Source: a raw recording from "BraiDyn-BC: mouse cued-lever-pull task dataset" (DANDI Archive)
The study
The dataset pairs wide-field calcium imaging of mouse neocortex with behavioural measurements over 15 training sessions, in which water-restricted, head-fixed mice learn to pull a lever with the right forelimb within 1 s of a tone and hold it for water.

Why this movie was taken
It is a clip from one of many sessions, collected to relate cortex-wide activity to movement and learning; it was not chosen for its content. Female VGluT1-Cre::Ai162 mouse, 110 days old, awake, training day 2. GCaMP6s in excitatory neurons reports population calcium, not single cells. Dorsal cortex through intact skull: olfactory bulbs at top, visual cortex at bottom, left hemisphere on left. Left panel: blue-excited fluorescence, fixed contrast. Right panel: blue minus violet dF/F (brighter = more active), -7.2% to +27.0%, against each pixel's 25th percentile in this clip; some blood-flow signal remains on vessels. 0-59.4 s, 199 frames about 0.3 s apart, each averaging 9 raw frames, so fast events blur. No scale. Tones (0.2 s, all missed, no water): 3.9, 9.8, 15.7, 21.6, 27.5, 33.5, 39.4 s. Lever pulled: 43.8, 46.4-59.4 s. Licks: intermittent 0.1-18.0, 45.0-45.6, 48.0-59.4 s.

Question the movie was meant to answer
How, if at all, does activity across the dorsal cortex vary with tones, lever pulls, licking and body movement?

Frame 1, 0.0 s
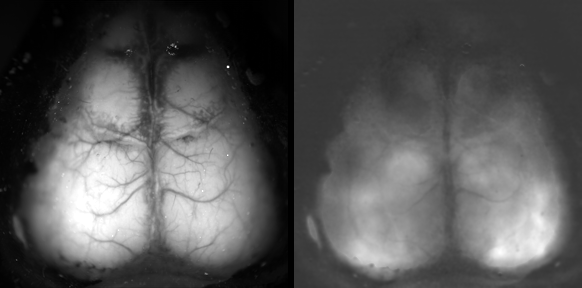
The excitatory neurons of this mouse's dorsal cortex carry GCaMP6s, which brightens when spiking and synaptic input raise calcium, so each pixel sums cell bodies and neuropil from thousands of cells. Frontal motor areas lie behind the olfactory bulbs, somatosensory cortex behind and lateral to them, and visual and retrosplenial cortex at the back. Thalamic input, long-range and callosal connections and arousal-related neuromodulation normally couple these areas, often giving mirrored activity in the two hemispheres. The clip tests whether tones, licking and forelimb pulls change this pattern in a mouse on only its second training day, when the tone may still mean little. GCaMP6s decays slowly, so calcium outlasts the spikes behind it.

Before any tone or pull, and with licking only about to be logged, the cortex is already active. Calcium is highest in posterior and posterolateral cortex, probably visual areas, more strongly on the right, with a second patch in each hemisphere near medial somatosensory (probably hindlimb or trunk) cortex, clearer on the left. Frontal motor cortex is comparatively quiet. This may be spontaneous activity or the tail of earlier movement or visual input; one frame cannot separate them. Vessels and the midline sinus absorb light, and their faint traces in dF/F mark residual blood signal.

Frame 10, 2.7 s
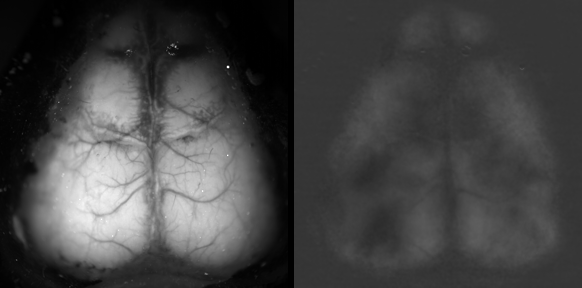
Excitatory activity comes in separate regional waves and then falls across much of the cortex, all before the first tone or any pull. The medial somatosensory patches strengthen by 0.6 s, more on the left, so they were not simply the decaying tail of earlier activity; they then fade. The load sensor reads about twice its session average over these first 2 s, so body movement may have driven them. Visual cortex declines until about 1.5 s, flares in both hemispheres at 1.8 s and is close to baseline by 2.7 s, later on the right. The mirrored flare suggests shared thalamic or callosal drive, spontaneous or perhaps visual. A fall this quick suggests that firing dropped sharply, though residual blood signal may contribute given GCaMP6s's slow decay.

By 2.7 s, visual cortex is low, especially on the left, while anterolateral frontal and sensorimotor cortex is faintly raised on both sides. Lick contacts run from 1.3 to 3.1 s, so this fits orofacial activity, though the band is weak. The brief left olfactory bulb darkening around 0.6–1.2 s may be blood-related, so I would not read it as neural silencing.

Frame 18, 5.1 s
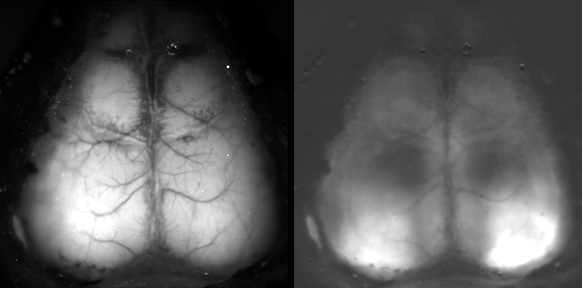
Excitatory neurons in visual cortex fire in two brief bilateral surges, one before the first tone and one after it. The earlier surge rises within one frame at 3.0 s, also shows in raw fluorescence, and is gone by 3.9 s. After the tone, calcium rises first in a small right posterior visual patch (4.2–4.8 s), then strongly in both hemispheres at 5.1 s, to about 25% dF/F. Because a similar flare needed no tone, and this one peaks over a second after tone onset, it is probably not a simple auditory response. Recurrent spontaneous or arousal-linked events, or visual input, fit better.

At 5.1 s, retrosplenial and midline cortex rise too, frontal cortex continues a slow climb begun at 4.2 s, and a somatosensory patch in each hemisphere stays low. Raw frontal fluorescence barely changes in the frames in which visual fluorescence gains 15–24%, so the surges are regional and not changes in lighting. Tissue outside the left cortical edge brightens with the cortex beside it, probably as scattered light. The fall after 3.0 s is slightly faster than the 0.36–0.51 s half-decay of GCaMP6s in mouse visual cortex [PMC4177405], so a drop of firing below baseline, or absorbing blood, may sharpen it. No pull is logged, so lever movement cannot explain them.

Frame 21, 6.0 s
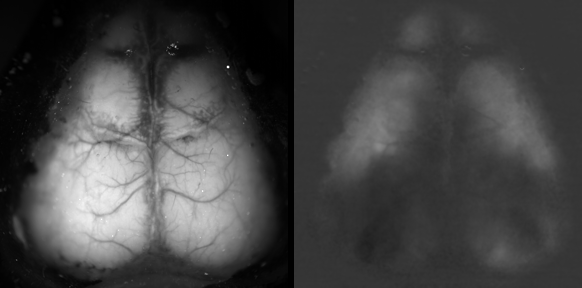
Excitatory activity moves from the back of the cortex to the front and sides. Visual cortex loses about half its surge by 5.4 s and is near baseline on the left by 5.7 s, leaving only a weak posterior remnant on the right at 6.0 s. Midline and retrosplenial cortex fall with it. Meanwhile an anterolateral band in both hemispheres, spanning frontal motor and lateral sensorimotor cortex (probably mouth, forelimb and whisker areas), gains calcium gradually and holds it, with a small focus at the back of the left band.

A similar, fainter frontal pattern appeared at 2.7 s after the 1.8 s flare, so this order may recur, though two cases do not show that one region drives the other. Lick contacts at 4.9–5.4 s fall inside this rise, so licking or facial movement is a plausible cause; because the band began to climb at 4.2 s, before the first of these contacts, it could include preparation or tongue movements that missed the sensor. With no pull logged and the tone about 2 s past, neither easily explains it. The olfactory bulbs also brighten, more on the left, perhaps with sniffing, though blood signal could contribute.

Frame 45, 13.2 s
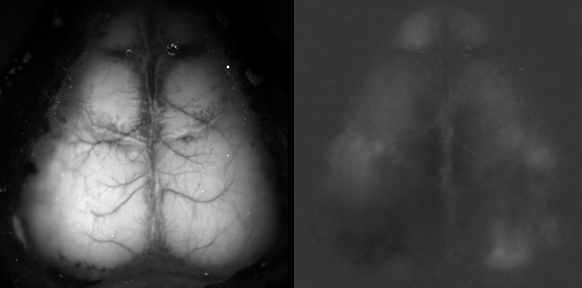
Excitatory cortex keeps alternating between sustained frontal and lateral activity and brief bilateral posterior surges. The anterolateral band holds through 7.2 s and spreads backward into medial somatosensory cortex by 7.5–7.8 s, during another lick bout (7.8–8.3 s), while visual cortex rises only modestly. Visual cortex then surges in both hemispheres at 9.3 s, with a weaker midline and retrosplenial rise peaking at 9.6 s, as the frontal band and olfactory bulbs dim. It is low at 10.8 s and surges again at 12.0 s, more strongly on the right.

The first surge is at full height about half a second before the 9.8 s tone, and the second comes about 2 s after it, which strengthens the case against a simple auditory response. Recurrent internal or arousal-linked events, or visual input, remain plausible. A round somatosensory region stays low on each side during both surges, so the pattern is regionally selective. A compact far-lateral focus on the right (perhaps whisker cortex) persists from 9.3 s, and by 11.4 s small patches appear at the posterolateral edge on both sides, perhaps lateral visual or auditory cortex.

By 13.2 s activity is confined mainly to lateral somatosensory cortex (probably whisker or mouth areas), right posterior visual cortex and the bulbs; the bright midline sinus probably reflects blood signal.

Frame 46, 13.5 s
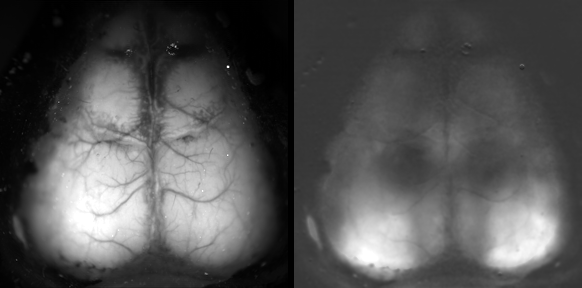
Excitatory neurons in visual cortex fire together in another bilateral surge. Within one frame, calcium climbs from below baseline on the left, and from a small posterior patch on the right, to about 24% dF/F across both visual areas; raw fluorescence rises by over 20% too. The right patch came first, as before the 5.1 s surge, but here it may simply be left over from the 12.0 s event. Retrosplenial and midline cortex rise more weakly, while a somatosensory region on each side stays low and the olfactory bulbs fade.

This surge comes 3.7 s after one tone and 2.2 s before the next, with no pull, so neither explains it. It falls within a lick bout that began at 12.0 s, but not at its onset. The irregular spacing fits shared thalamocortical or arousal-linked drive, or visual input. Raw frontal and somatosensory fluorescence changes by only about 1% in the same frame, so the surge is a regional rise and not a change in illumination; the tissue outside the left cortex probably brightens by scattering light from the cortex beside it.

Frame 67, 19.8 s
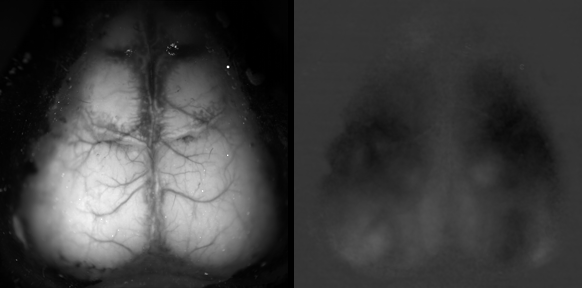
Excitatory cortex passes from a lateral to a medial somatosensory state, then loses its frontal and lateral activity after licking stops while the midline and visual areas surge. By 14.4 s visual cortex has lost its surge and the anterolateral band is active on both sides, a third case of this order. The paired medial somatosensory patches, probably hindlimb or trunk, rise from 14.7 s and peak at 15.6 s. The rise began a second before the 15.7 s tone, so the tone did not start it; the load sensor reads over twice its average at 14–16 s, which favours body or posture movement. A weaker bilateral visual rise peaks at 16.2–16.5 s and fades first on the right, and the left visual area rises again alone at 17.4 s.

The anterolateral band is active at 17.7 s, weakens by 18.6 s and lies below baseline on both sides at 19.8 s. The last lick in this bout was at 18.0 s, so this strengthens the link to mouth or facial movement. At 19.2 s, with no licks, visual cortex surges together with retrosplenial and medial parietal cortex along the whole midline, while frontal and lateral cortex stays flat. This medial surge is largely over by 19.8 s. Lower arousal, or blood-volume change deepening the lateral dip, could also contribute.

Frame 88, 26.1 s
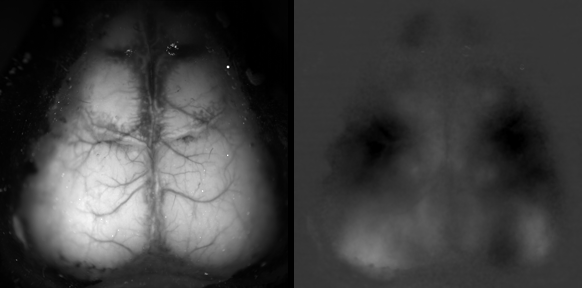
Without any logged licks or pulls, excitatory cortex sinks into a brief quiet state and leaves it through a frontal motor burst. At 20.4 s sensorimotor and visual cortex lie below baseline on both sides. At 21.0 s visual cortex surges, and frontal motor cortex rises with it, peaking at 21.3 s at about 14–17% dF/F in both hemispheres, its strongest activity so far, as the visual surge halves. The burst precedes the 21.6 s tone, so it is not a response to it; frontal motor cortex can evidently fire strongly without a lick or pull. Movement too slight for the lever, or an aborted action, could accompany it.

The paired medial somatosensory patches are raised within the burst and stay raised as frontal cortex quiets by 22.8 s, outlasting it with a compact left visual focus; by 24.0 s a right somatosensory focus and the left visual focus stand out. The load sensor is well above average (1.7) at 22–24 s, which fits hindlimb or trunk movement, and because the patches were up before the tone it need not have prompted them.

Visual cortex surges again at 24.9 s with retrosplenial cortex and a weaker medial frontal rise, then fades unevenly. Lateral sensorimotor cortex falls well below baseline on both sides through 26.1 s, consistent with little mouth or forelimb drive, although vessel-like branching within the dips suggests that blood signal contributes.

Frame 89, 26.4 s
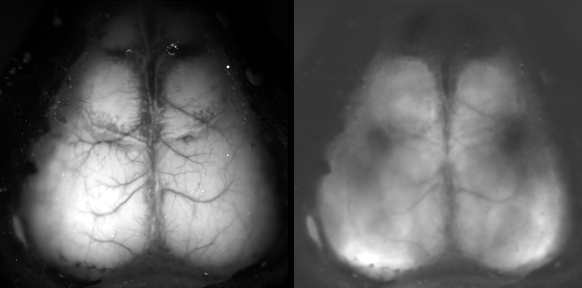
Excitatory neurons fire almost everywhere in dorsal cortex within one frame. Frontal, midline, retrosplenial, somatosensory and visual areas rise together in both hemispheres, most at the posterolateral visual margins, and raw cortical fluorescence gains 11–15%. The earlier pattern persists beneath the rise: lateral sensorimotor cortex remains relatively low on both sides, as does part of right visual cortex, suggesting that a shared component was added to ongoing regional activity.

The olfactory bulbs and non-neural specks brighten by only about 2% in the same frame, so the event belongs to the cortex and is not a fluctuation in excitation light; the tissue outside the left cortex brightens as it scatters light from the cortex beside it. A cortex-wide arousal or neuromodulatory pulse could synchronise the areas. No lick or pull is logged, the next tone is 1.1 s away, and the load sensor averages only about half its usual level, so a sustained body movement is unlikely, although a twitch could be averaged out. Large, brief cortex-wide events are also a known abnormality in some GCaMP6 mouse lines, chiefly Emx1-Cre with Ai93 [PMC5604087]; this is a different line, and imaging alone cannot exclude it.

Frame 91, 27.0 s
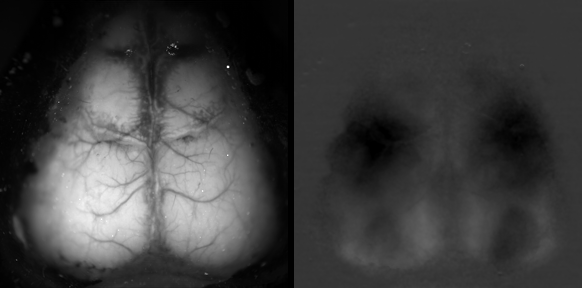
Excitatory cortex falls back to the posterior-active, lateral-quiet state of 26.1 s as the cortex-wide event ends. The shared activity is much weaker at 26.7 s and gone by 27.0 s in frontal, somatosensory and visual areas alike, so they stop together as well as start together. A loss over about 0.6 s is only somewhat faster than GCaMP6s half-decay in mouse visual cortex (0.36–0.51 s) [PMC4177405], so firing probably ended abruptly and may have dropped below its earlier level.

Lateral sensorimotor cortex is again well below baseline in both hemispheres, most broadly on the left. Its deepening since 26.4 s is mostly the end of the shared event, and branching within the left dip again points to some blood signal. Medial visual cortex stays slightly raised on both sides, with weaker posterior margins around a low central visual area, clearest on the right. Activity there is therefore uneven, perhaps dividing primary from higher visual areas. All this precedes the 27.5 s tone, without licks or pulls, in one of the stillest stretches so far by the load sensor.

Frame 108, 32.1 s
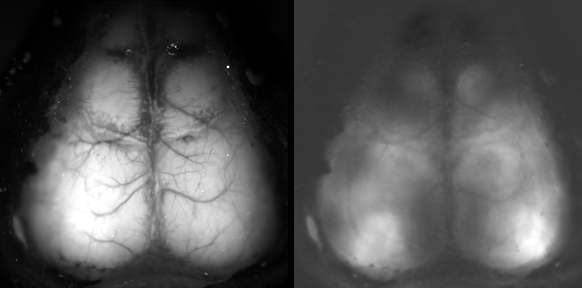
Excitatory cortex falls into a deeper trough, then recovers from back to front into a broad active state, without logged licks or pulls. By 27.9 s, shortly after the tone, sensorimotor and visual areas are well below baseline while the midline is spared. The sensorimotor dip was already forming before the tone, so the tone did not start it; reduced drive plus residual blood signal is likely. The trough fills the stillest stretch so far, with body movement at 0.4–0.5 of its session average, which fits low arousal and little movement feedback.

At 28.8 s frontal cortex rises faintly on both sides and a right visual focus appears, stronger by 29.4 s. Both weaken by 30.3 s as the trough lifts, leaving a small left lateral somatosensory (perhaps whisker) focus. Visual cortex then rises bilaterally by 31.2 s, and by 32.1 s activity includes somatosensory cortex and small medial frontal foci, with retrosplenial cortex lagging. Body movement rises again over the same seconds, to 1.2 at 30–32 s and 1.5 in the next 2 s, so renewed movement or arousal probably drives the recovery.

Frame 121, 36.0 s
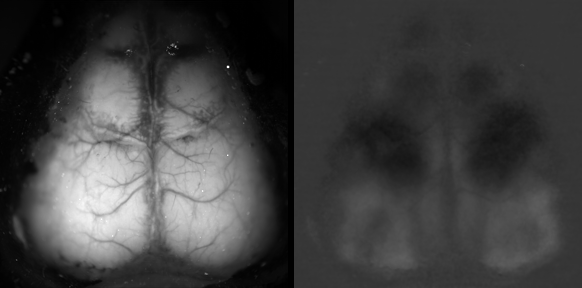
Excitatory cortex passes from broad somatosensory and visual activity into another sensorimotor trough, with no licks or pulls logged. By 32.7 s the paired medial somatosensory patches (probably hindlimb or trunk) strengthen while lateral frontal cortex falls below baseline and the bulbs brighten, a regional split that a global light change would not produce. The patches are already fading at 33.3 s, before the 33.5 s tone, which further weakens the idea that tones trigger them. The load sensor is raised while they are high (1.5 at 32–34 s) and falls as they fade (0.8, then 0.3 by 36–38 s), so trunk or limb movement is the likelier cause.

Visual cortex outlasts them, weakens by 34.8 s, then surges bilaterally at 35.4 s with the somatosensory patches low. This is almost 2 s after the tone, so a simple auditory response is again unlikely.

By 36.0 s visual cortex is only slightly raised, strongest around its margins. Sensorimotor cortex is well below baseline and paired medial frontal foci slightly so, while the midline is spared. The frontal and somatosensory areas active at 32.1 s thus fall together, suggesting shared drive or coupling, though residual blood signal may deepen the trough.

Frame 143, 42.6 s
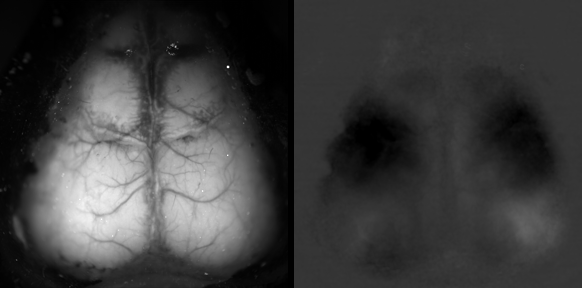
Excitatory cortex cycles through medial, posterior and frontal states into another lateral sensorimotor trough, with no licks or pulls logged. At 37.2 s frontal motor, medial parietal and retrosplenial cortex are slightly raised in both hemispheres while lateral sensorimotor and visual areas are low, at the stillest point of the clip so far. Visual cortex then surges bilaterally at 38.7 s, before the tone, with midline cortex, and has faded by 39.3 s. After the 39.4 s tone it rises unevenly from 39.9 s and peaks at 40.5–40.8 s as anterolateral frontal cortex rises weakly. The surge before the tone and the differing delays after other tones leave a tone response unproven.

By 41.4 s the surge is gone and sensorimotor cortex is well below baseline. Frontal motor cortex then bursts in both hemispheres at 41.7–42.0 s, to about 12% dF/F, while visual cortex dips below baseline. It comes about 2 s before the pull at 43.8 s, so it could reflect preparation or an attempted movement, but the similar burst at 21.3 s led to no pull.

The burst is over by 42.6 s, when the sensorimotor trough is deepest on the left and right lateral visual cortex recovers. Left forelimb cortex shows no rise at this point, 1.2 s before the pull; the vessel-like branching again suggests some blood signal.

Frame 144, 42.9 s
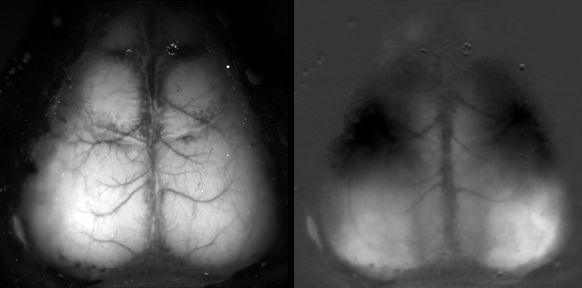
Excitatory neurons in visual cortex fire in another bilateral surge, with lateral sensorimotor cortex still in its trough. Calcium rises within one frame across both visual areas, most strongly in the right lateral region that was already recovering at 42.6 s; raw fluorescence gains about 17%. Retrosplenial and medial parietal cortex rise less, with a clear step at the medial edge of visual cortex, so the pattern is regional.

No tone, lick or pull coincides, but the pull follows in 0.9 s and the load sensor has risen to 1.5 of its average at 42–44 s, so posture or limb movement, or arousal, could contribute. Similar surges occurred far from any pull, so this is not clearly preparation, and left forelimb cortex remains well below baseline.

Vessels and non-neural specks stand out because the image shifts by about a tenth of a pixel. That outlines sharp edges but cannot create a broad rise, and frontal fluorescence falls slightly in the same frame, so the surge is neural in origin and not a change of light.

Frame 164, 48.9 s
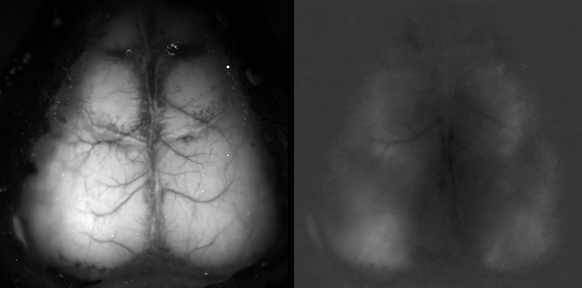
Excitatory cortex shifts from the visual surge to a somatosensory state around the first pull. Paired medial somatosensory patches (probably hindlimb or trunk) begin to rise at 43.5 s, just before the pull, as the lateral trough lifts; at 43.8 s the bulbs are bright and frontal cortex low. The patches peak at 44.4 s, about 0.6 s after the pull began, at 21% dF/F on the left and 16% on the right, the left compact and the right broader, and small medial frontal foci follow by 45.0 s as licking begins. Body movement is at its highest for the clip (2.3 at 44–46 s), so bracing or limb feedback is the likeliest drive, and the left focus is opposite the pulling forelimb. Yet similar patches arose with movement and no pull, and these fade through 46.8 s although a second pull began at 46.4 s. Lever displacement alone therefore does not sustain them.

Visual cortex builds up again from 46.8 s to 48.0 s, now mainly on the left and over more than a second, unlike the abrupt surges before it. By 48.9 s it weakens while a faint anterolateral band appears on both sides, soon after licking resumes, which fits orofacial activity. Midline and retrosplenial cortex fall below baseline, perhaps partly through blood-volume change.

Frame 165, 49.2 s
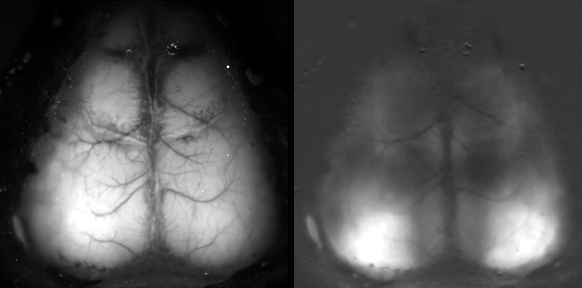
Excitatory neurons in visual cortex fire together again before the 48.0 s event has fully faded, this time about equally in both hemispheres. Within one frame, calcium climbs from a modest, left-weighted level to about 27% dF/F, the strongest visual surge so far, and raw fluorescence gains about 20%. The left bias at 48.0 s was therefore not lasting, which fits a shared thalamic, callosal or arousal-related drive whose balance varies between events.

Retrosplenial and medial parietal cortex recover from below baseline but rise far less, with a clear step at the medial visual border. A rounded somatosensory region stays low on each side, deepest on the right, and the anterolateral band stays faint. The lever has been pulled since 46.4 s and licking since 48.0 s, so neither onset explains this surge, though a lick or body movement within the bout could.

Non-neural specks stand out through an image shift of about a tenth of a pixel, and tissue outside the left cortex scatters light from the cortex beside it. Frontal fluorescence changes by only about 2%, so neither displacement nor lighting accounts for the surge.

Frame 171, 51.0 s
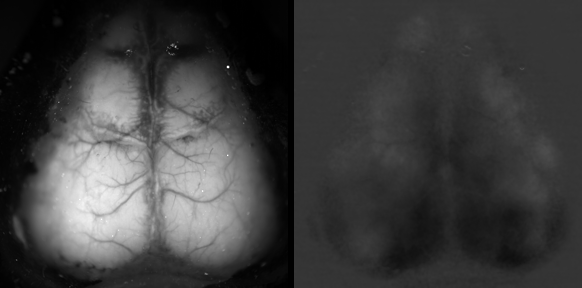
Excitatory activity again passes from visual cortex to the front and sides, then subsides into a posterior trough. Visual calcium falls sharply on both sides at 49.5 s and is near baseline by 50.1 s, while the anterolateral band (probably mouth, forelimb and whisker areas) strengthens and stands out at 49.8 s. The band begins rising before the visual surge ends, so the phases overlap and need not be a single travelling wave. The bulbs brighten more on the left, as at 6.0 s, perhaps with sniffing.

The band then fades by 50.4 s, leaving weak left somatosensory and right far-lateral foci, although the lever is still pulled and the licking period continues. Holding the lever alone therefore does not sustain it; individual licks could still contribute.

By 51.0 s retrosplenial and medial visual cortex are well below baseline, more broadly on the right, with the midline spared. Reduced firing is plausible, but a dip nearly 2 s after strong visual activity could also include a delayed blood-volume increase that the violet correction leaves behind.

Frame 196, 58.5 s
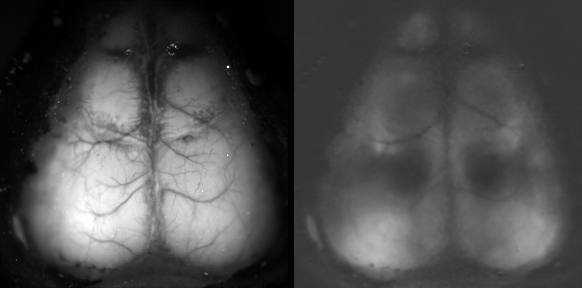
Excitatory cortex enters a more sustained frontal and lateral state while the mouse licks and holds the lever, with visual surges superimposed on it. By 52.2 s the anterolateral band is active on both sides and visual cortex is low apart from a right posterior focus. Visual cortex surges at 53.4–53.7 s, collapses by 54.6 s, surges again at 56.7 s, more strongly on the left and with retrosplenial and medial parietal cortex, drops below baseline by 57.9 s and returns bilaterally at 58.5 s. Because the band precedes the first surge and outlasts it, my posterior-to-frontal order is not a fixed sequence.

As the broader band weakens, compact lateral somatosensory foci (probably forelimb, mouth or whisker) persist from 53.4 s to 58.5 s. Feedback from licking or lever holding is plausible. Body movement is below average throughout (0.7–0.8 from 52 s), so general movement does not explain the band. The similar early band without pulls favours licking, and the bilateral foci do not specifically indicate the right forelimb.

More medial somatosensory patches rise to about 6% at 55.5–55.8 s but are low during the final surge, showing regional selectivity.

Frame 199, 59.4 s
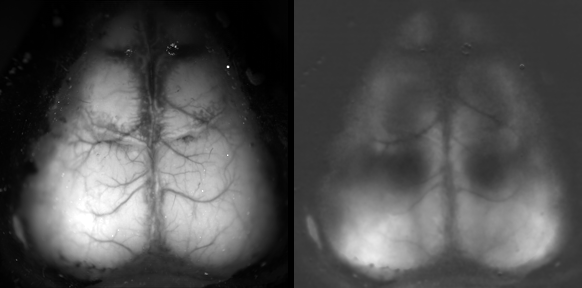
Excitatory neurons in visual cortex fire together twice within a second, while a sensorimotor pattern continues beneath. The 58.5 s surge persists at 58.8 s, falls close to baseline in both hemispheres at 59.1 s, then returns stronger at 59.4 s with retrosplenial and medial parietal cortex. Shared thalamic or arousal-linked drive, or visual input, could synchronise the hemispheres.

The visual signal drops by about two-thirds in one 0.3 s frame, quicker than the GCaMP6s half-decay of 0.36–0.51 s reported in visual cortex [PMC4177405], so firing must have stopped abruptly, and absorbing blood may have sharpened the fall. Frontal fluorescence changes by about 1% or less in the same frames, and the anterolateral band, compact left somatosensory focus and bulbs survive the collapse while medial somatosensory cortex stays low, so a change in light cannot explain it.

The lever is held and the licking period continues, so neither state alone sets visual activity. Across the clip, licking fits frontal and lateral activity best, though not exclusively, and body movement fits the medial somatosensory patches best; tones and pulls show no consistent response.

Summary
Excitatory neurons across the dorsal cortex, reported by GCaMP6s as population calcium, moved through recurring and mostly bilateral regional states. Visual cortex surged about 20 times, for example at 3.0, 5.1, 13.5, 19.2, 40.8, 49.2 and 59.4 s, often while a somatosensory region on each side stayed low. Frontal motor cortex burst in both hemispheres at 21.3 and 42.0 s, with no lick or pull, and at 26.4 s almost the whole dorsal cortex fired together. A weaker anterolateral band was active during the early licking period (about 5–8, 14.4 and 17.7 s), fell below baseline by 19.8 s after licking stopped, and returned around 49–58 s. Without licks, lateral sensorimotor cortex sank into troughs (25–31, 36–38 and 41–43 s). Paired medial somatosensory patches rose at 0.6, 7.8, 15.6, 21.3–22.8, 32.4 and 44.4 s.

Callosal, thalamic and arousal-related inputs are known to couple these areas and probably shape the mirrored patterns. Posterior surges sometimes preceded frontal activity, but 52.2–53.4 s showed that this order is not fixed. Visual surges left frontal fluorescence almost unchanged, and the 26.4 s event spared the olfactory bulbs, so neither was a lighting fluctuation; residual blood signal may sharpen the falls and deepen the troughs.

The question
The movie answers this partly. Licking goes with anterolateral and lateral sensorimotor activity: lateral cortex averages about 4–5% dF/F in lick frames and below 1% otherwise, and at 52–58 s the band persists while body movement is below average. Body movement goes with the medial somatosensory patches (r about 0.66 across 2 s bins), which are largest at 44–46 s, when movement peaks, and lowest at 27–30 s, when the mouse is nearly still; two later sessions of this mouse show the same link. Tones evoke no consistent response: visual surges followed three of seven tones within 1.5 s (5.1, 16.5, 40.8 s), at differing delays, and many others fit no tone. The first pull is preceded by a frontal burst about 2 s earlier and accompanied by the medial patches, but a similar burst and similar patches occurred without pulls. With two pulls, the second overlapping licking, pull effects cannot be isolated.

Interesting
1. Frontal motor cortex bursts twice without a lick or pull, once just before a tone that was missed (21.3 s) and once about 2 s before the first pull (42.0 s). This could be preparation, an aborted action or an unseen movement. The bursts are clear, their meaning uncertain. Forelimb and face video, and aligning many such bursts to lever movement, would test this.

2. At 26.4 s nearly all dorsal cortex rises by 11–15% in one frame and falls within 0.6 s, during low body movement. This could be an arousal pulse or an abnormal synchronous event of the kind reported in some GCaMP6 lines [PMC5604087]. I am confident that it is cortical, not of its cause. Electrical recording and pupil video would separate these.

3. Lateral sensorimotor cortex falls bilaterally when licking is absent, deepest when the mouse is stillest, with vessel-like branching in the dips. This could mean reduced orofacial drive, lower arousal or uncorrected blood volume. The dips are clear, their cause uncertain. Fuller haemodynamic correction, a calcium-insensitive fluorophore control and aligning many sessions to lick offset would separate these.

